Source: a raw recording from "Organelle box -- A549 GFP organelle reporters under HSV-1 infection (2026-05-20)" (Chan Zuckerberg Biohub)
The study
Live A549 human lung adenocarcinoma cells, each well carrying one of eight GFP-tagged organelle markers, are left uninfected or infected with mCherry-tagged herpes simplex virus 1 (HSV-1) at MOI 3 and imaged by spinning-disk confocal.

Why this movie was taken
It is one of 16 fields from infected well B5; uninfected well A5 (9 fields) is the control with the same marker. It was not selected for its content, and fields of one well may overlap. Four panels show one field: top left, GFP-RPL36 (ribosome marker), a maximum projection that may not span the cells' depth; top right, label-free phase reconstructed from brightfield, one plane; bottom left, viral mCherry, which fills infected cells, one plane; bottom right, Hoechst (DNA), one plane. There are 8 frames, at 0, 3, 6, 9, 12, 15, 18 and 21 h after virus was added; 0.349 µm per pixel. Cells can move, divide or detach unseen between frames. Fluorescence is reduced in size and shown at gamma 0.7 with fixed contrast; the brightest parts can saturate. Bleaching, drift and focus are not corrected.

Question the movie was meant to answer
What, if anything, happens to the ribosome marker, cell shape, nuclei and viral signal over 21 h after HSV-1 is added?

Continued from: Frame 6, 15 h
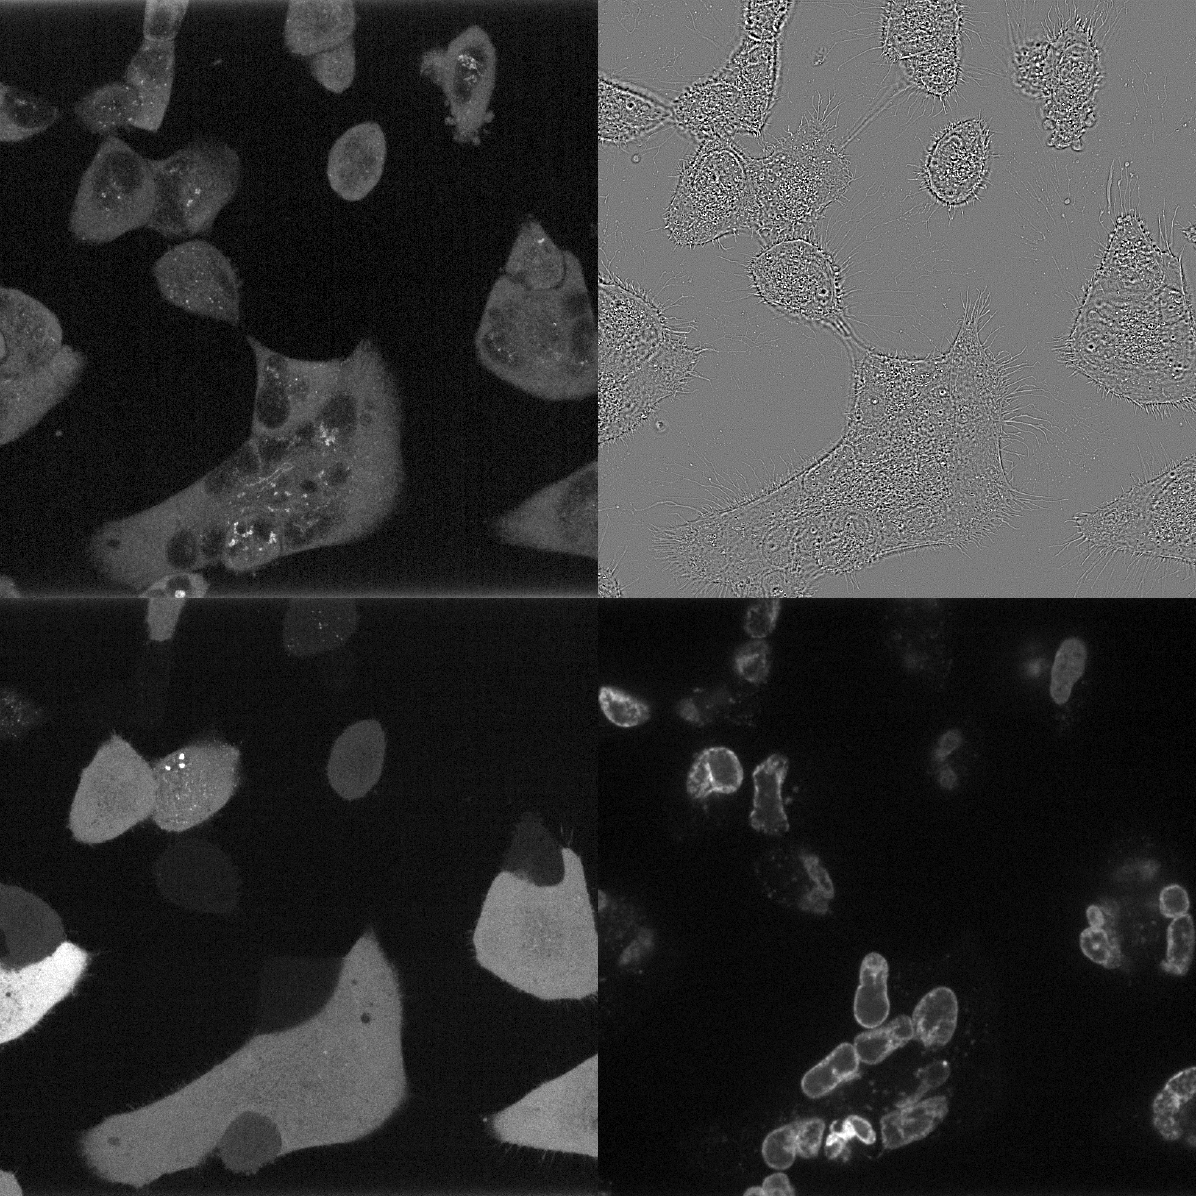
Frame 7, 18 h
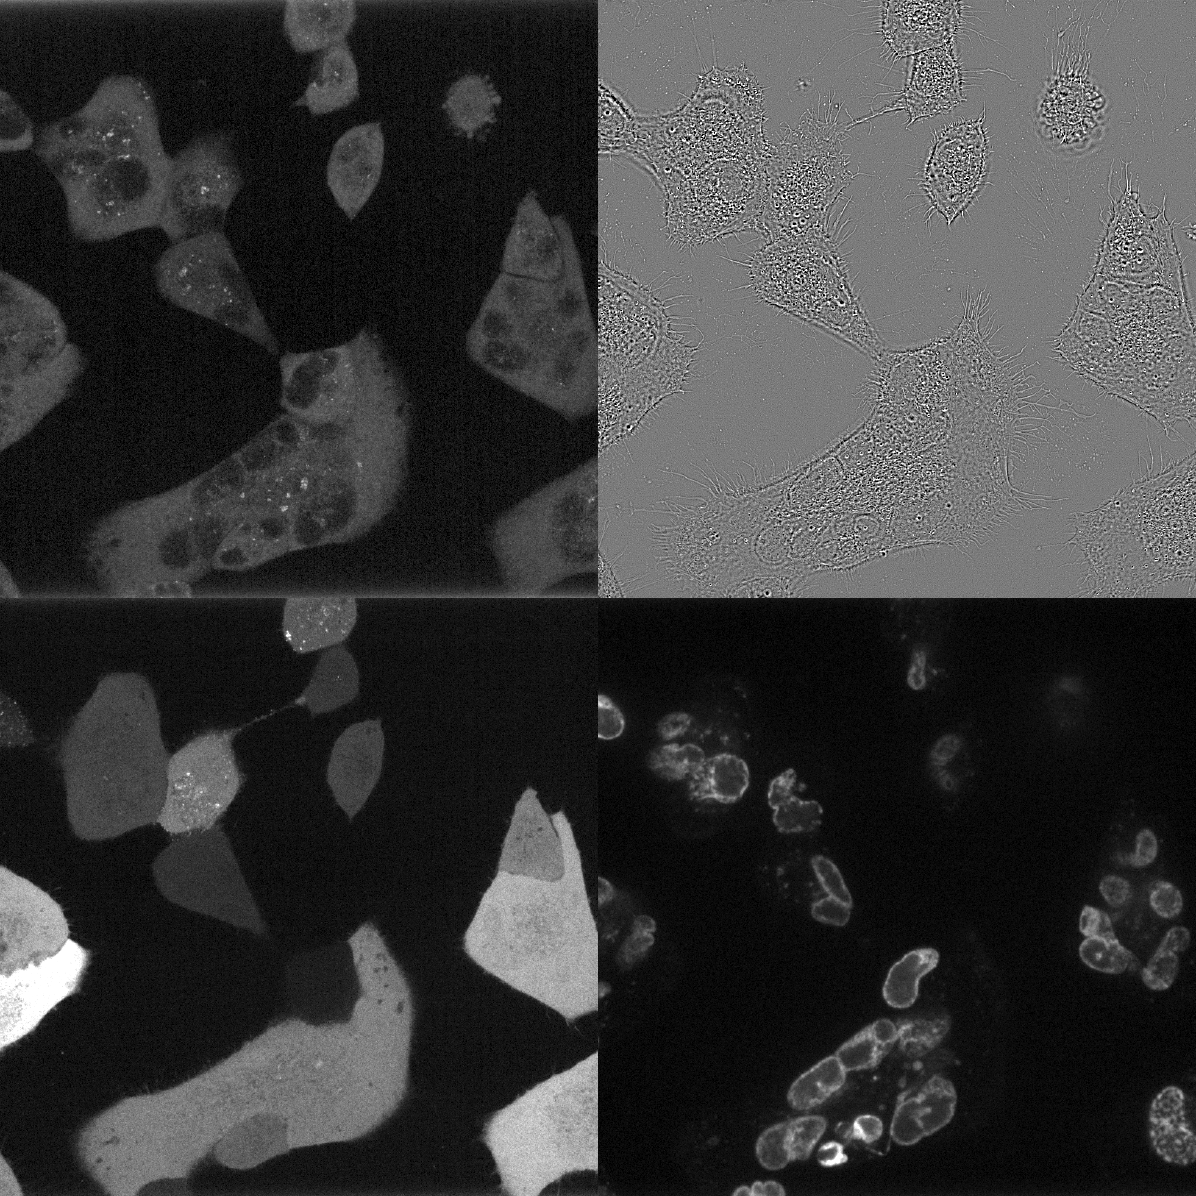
A second group has probably fused. At 15 h the upper-left cluster held one strongly mCherry-positive cell beside neighbours with little signal; now one larger body carries uniform, dimmer mCherry around several nuclei. Its area has about doubled and its mCherry level halved while the total stayed nearly the same, as expected if one cell's reporter was diluted into mCherry-poor cytoplasm. The reporter can therefore fall while infection advances, another reason it is a poor clock. The punctate neighbour and the small cell adjoining the first syncytium stay separate.

Elsewhere viral output still rises: the dimmer partners in the left and right groups, the clumped-nucleus cell and cells at the top have all brightened.

The first syncytium's RPL36 threads have broken into scattered puncta, and its nuclei are dark with little compact nucleolar signal, so nucleolar disruption persists. Cytoplasmic RPL36 is about a fifth dimmer than at 0 h, against about a tenth in uninfected fields, so bleaching alone is unlikely to explain it; loss or thinning remain possible.

The clumped nucleus is now two bright, compact Hoechst masses without RPL36-rich nucleoli, one still joined by a fine Hoechst thread toward a syncytial nucleus. The cell keeps its border and its mCherry has about doubled, so it is damaged but not lysed; nucleolar loss may reflect infection as much as dying.

The blebbing mCherry-negative cell has rounded on retraction fibres, with its nucleus out of focus; it is probably dying, though mitosis remains possible.

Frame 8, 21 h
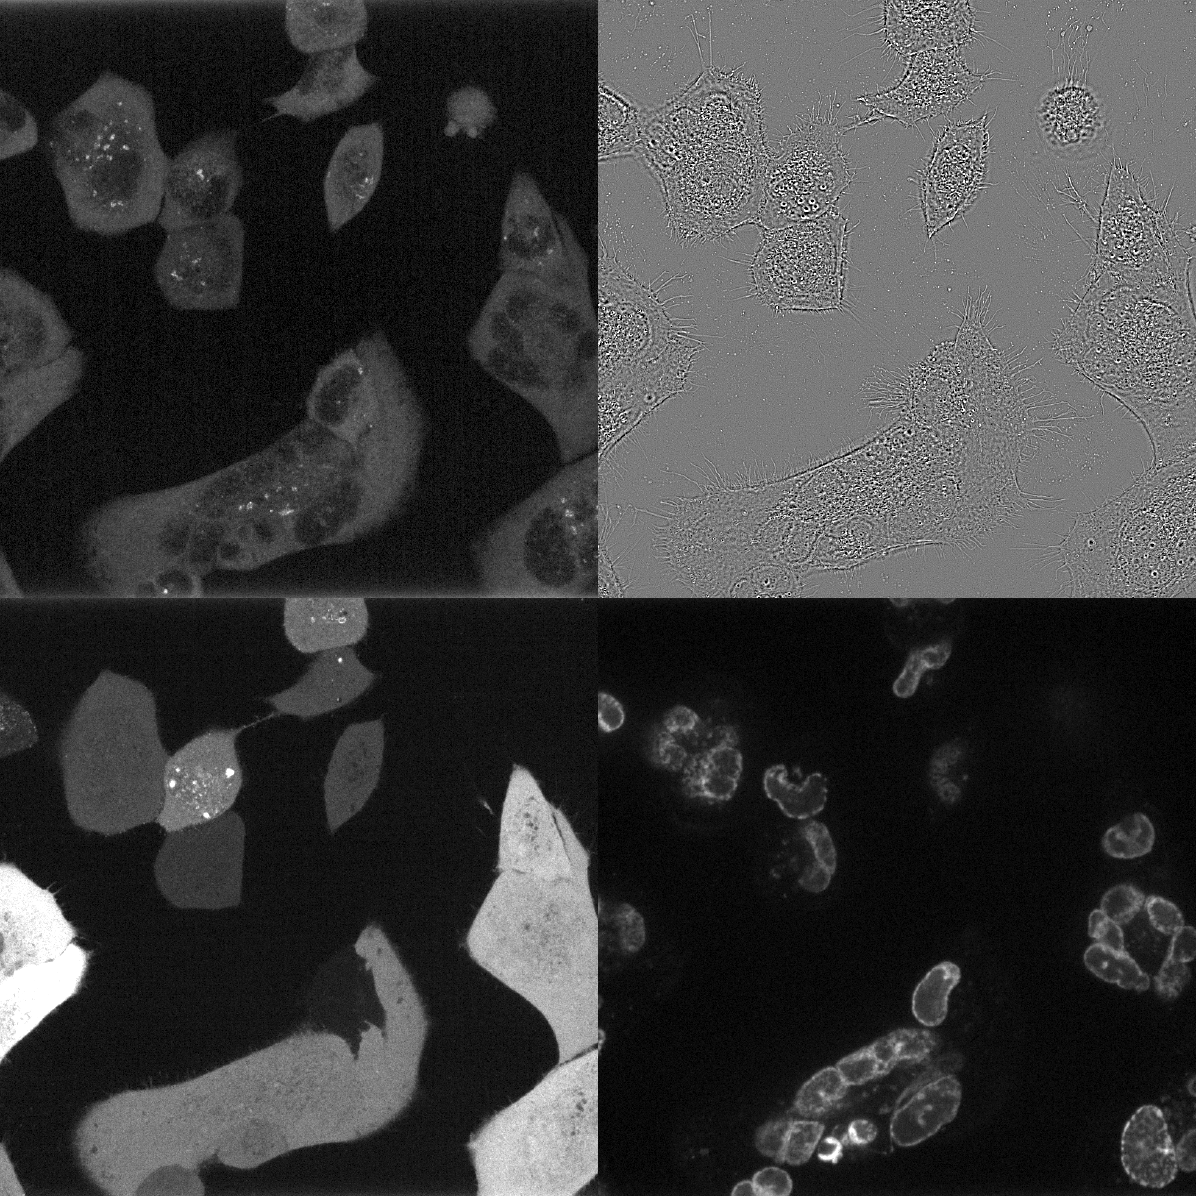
The infected cells are now in late-stage reorganisation. In the right-hand body, the nuclei close a ring around a chromatin-free centre that they have flanked since 12 h and largely surrounded by 18 h. Shared placement of several nuclei supports the suspected fusion; microtubules could position them, but this is a guess, and HSV-1 ICP0 dismantles microtubules in other work (PMC2882321). The smaller neighbour has caught up with this body's mCherry level across a persistent border. Mixing across a partial opening, or its own expression, could do this; the body itself has not dimmed.

The first syncytium still has not absorbed its mCherry-poor neighbour, although their boundary has become ragged, suggesting retraction or overlap. The clumped-nucleus cell has reached about 70% of the syncytium's mCherry level and its outline is fading, so it may be expressing more or beginning to mix.

Chromatin displacement is spreading: the lower-right nucleus has gained a bright, beaded rim around a still speckled interior, and the upper-left syncytium's nuclei have patchy, broken-looking outlines. RPL36 clusters are now clear in more infected cells, including the spindle-shaped one, while cytoplasmic signal persists. In the upper-left neighbour, several large mCherry bodies have appeared among many small puncta, perhaps aggregates or vesicles.

The rounded mCherry-negative cell still blebs and has not divided, favouring death over mitosis. Uninfected fields at this time are nearly confluent, with bright compact nucleoli and no mCherry, so retraction and nucleolar loss belong to the infected well.

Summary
RPL36 reports ribosomal protein in the cytoplasm and in nucleoli, where large subunits are assembled. From 0 to 3 h the A549 cells kept this pattern and spread into a gap. By 6 h they had begun to draw apart on retraction fibres, with RPL36-rich nucleoli largely intact and mCherry still at background; cell cover fell from 85% at 3 h to about 37% at 12 h and then levelled off. Viral reporter expression became detectable at 9 h and rose unevenly. By 12 h, evenly shared mCherry around several nuclei made a syncytium (a fused multinucleate cell) likely, and a second probably formed by 18 h, when one cell's mCherry was diluted into a body twice as large with the total unchanged. By 15 h, infected nuclei had Hoechst-rich rims around dim centres, fitting viral replication compartments displacing chromatin, although viral DNA was not labelled. Compact nucleolar RPL36 had largely disappeared from the first syncytium, where the marker formed threads and later puncta. By 21 h, RPL36 clusters and rimmed chromatin were more widespread, while cytoplasmic RPL36 persisted. Most infected cells still visible late were attached, so late infection here meant reorganisation more than visible lysis.

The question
The movie and the uninfected fields checked together answer most of it. RPL36 goes from bright nucleoli (0, 6 h) to mixed loss and retention (9, 12 h), threads (15 h) and scattered clusters (18, 21 h). The brightest nuclear RPL36 falls by about 60% over 21 h, against about 15 to 20% in three uninfected fields. Cytoplasmic RPL36 falls by about a quarter, against 5 to 8%, so bleaching alone does not explain it, but thinning and cell shape prevent reading it as ribosome loss. Cells retract from 6 h, whereas uninfected cells spread to near confluence (95 to 99% cover); some infected cells probably fuse by 12 to 18 h. Chromatin rimming begins around 9 to 12 h and is clear from 15 h. mCherry is absent through 6 h, appears at 9 h and then climbs in most cells; the control shows none. Two other fields of the infected well also retract and lose bright nucleoli. This supports HSV-1 as the cause, including of retraction that precedes the reporter, but only one well per condition was compared.

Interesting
1. RPL36 threads lie between syncytial nuclei at 15 h and become puncta by 18 to 21 h. A syncytium-like body in another infected field shows a similar fibrous RPL36 pattern at 9 h, then puncta, so this is probably not a one-off. They may be released nucleolar material, aggregates or membrane-associated protein. In other work HSV-1 draws ribosomal proteins into nuclear chaperone-rich domains (PMC12204162), but these threads seem to lie outside nuclei. I am sure of the pattern, unsure of its identity. Test with untagged RPL36, nucleolin, rRNA, HSC70 and ER labels, plus correlative electron microscopy.

2. A mCherry-poor cell beside the first syncytium has rimmed chromatin, yet stays mCherry-poor and apparently unfused from 12 to 21 h. Its faint signal lies above background and roughly doubles while the syncytium's rises fourfold, which favours weak or late expression, though stress from its neighbour or slight leakage is possible. Confidence is high for the low reporter, moderate for non-fusion. Stain for ICP4, ICP8 and gD, and use dye transfer to test cytoplasmic continuity.

3. Nuclei in the right-hand body flank a chromatin-free centre from 12 h, largely surround it by 18 h and close a ring by 21 h; the first syncytium's nuclei similarly line a central zone holding the RPL36 puncta. This could be microtubule-driven positioning around shared centrosomes, although HSV-1 ICP0 dismantles microtubules in other work (PMC2882321). Confidence is moderate for the arrangement, low for the mechanism. Image tubulin and pericentrin, and add nocodazole or a dynein inhibitor after fusion.

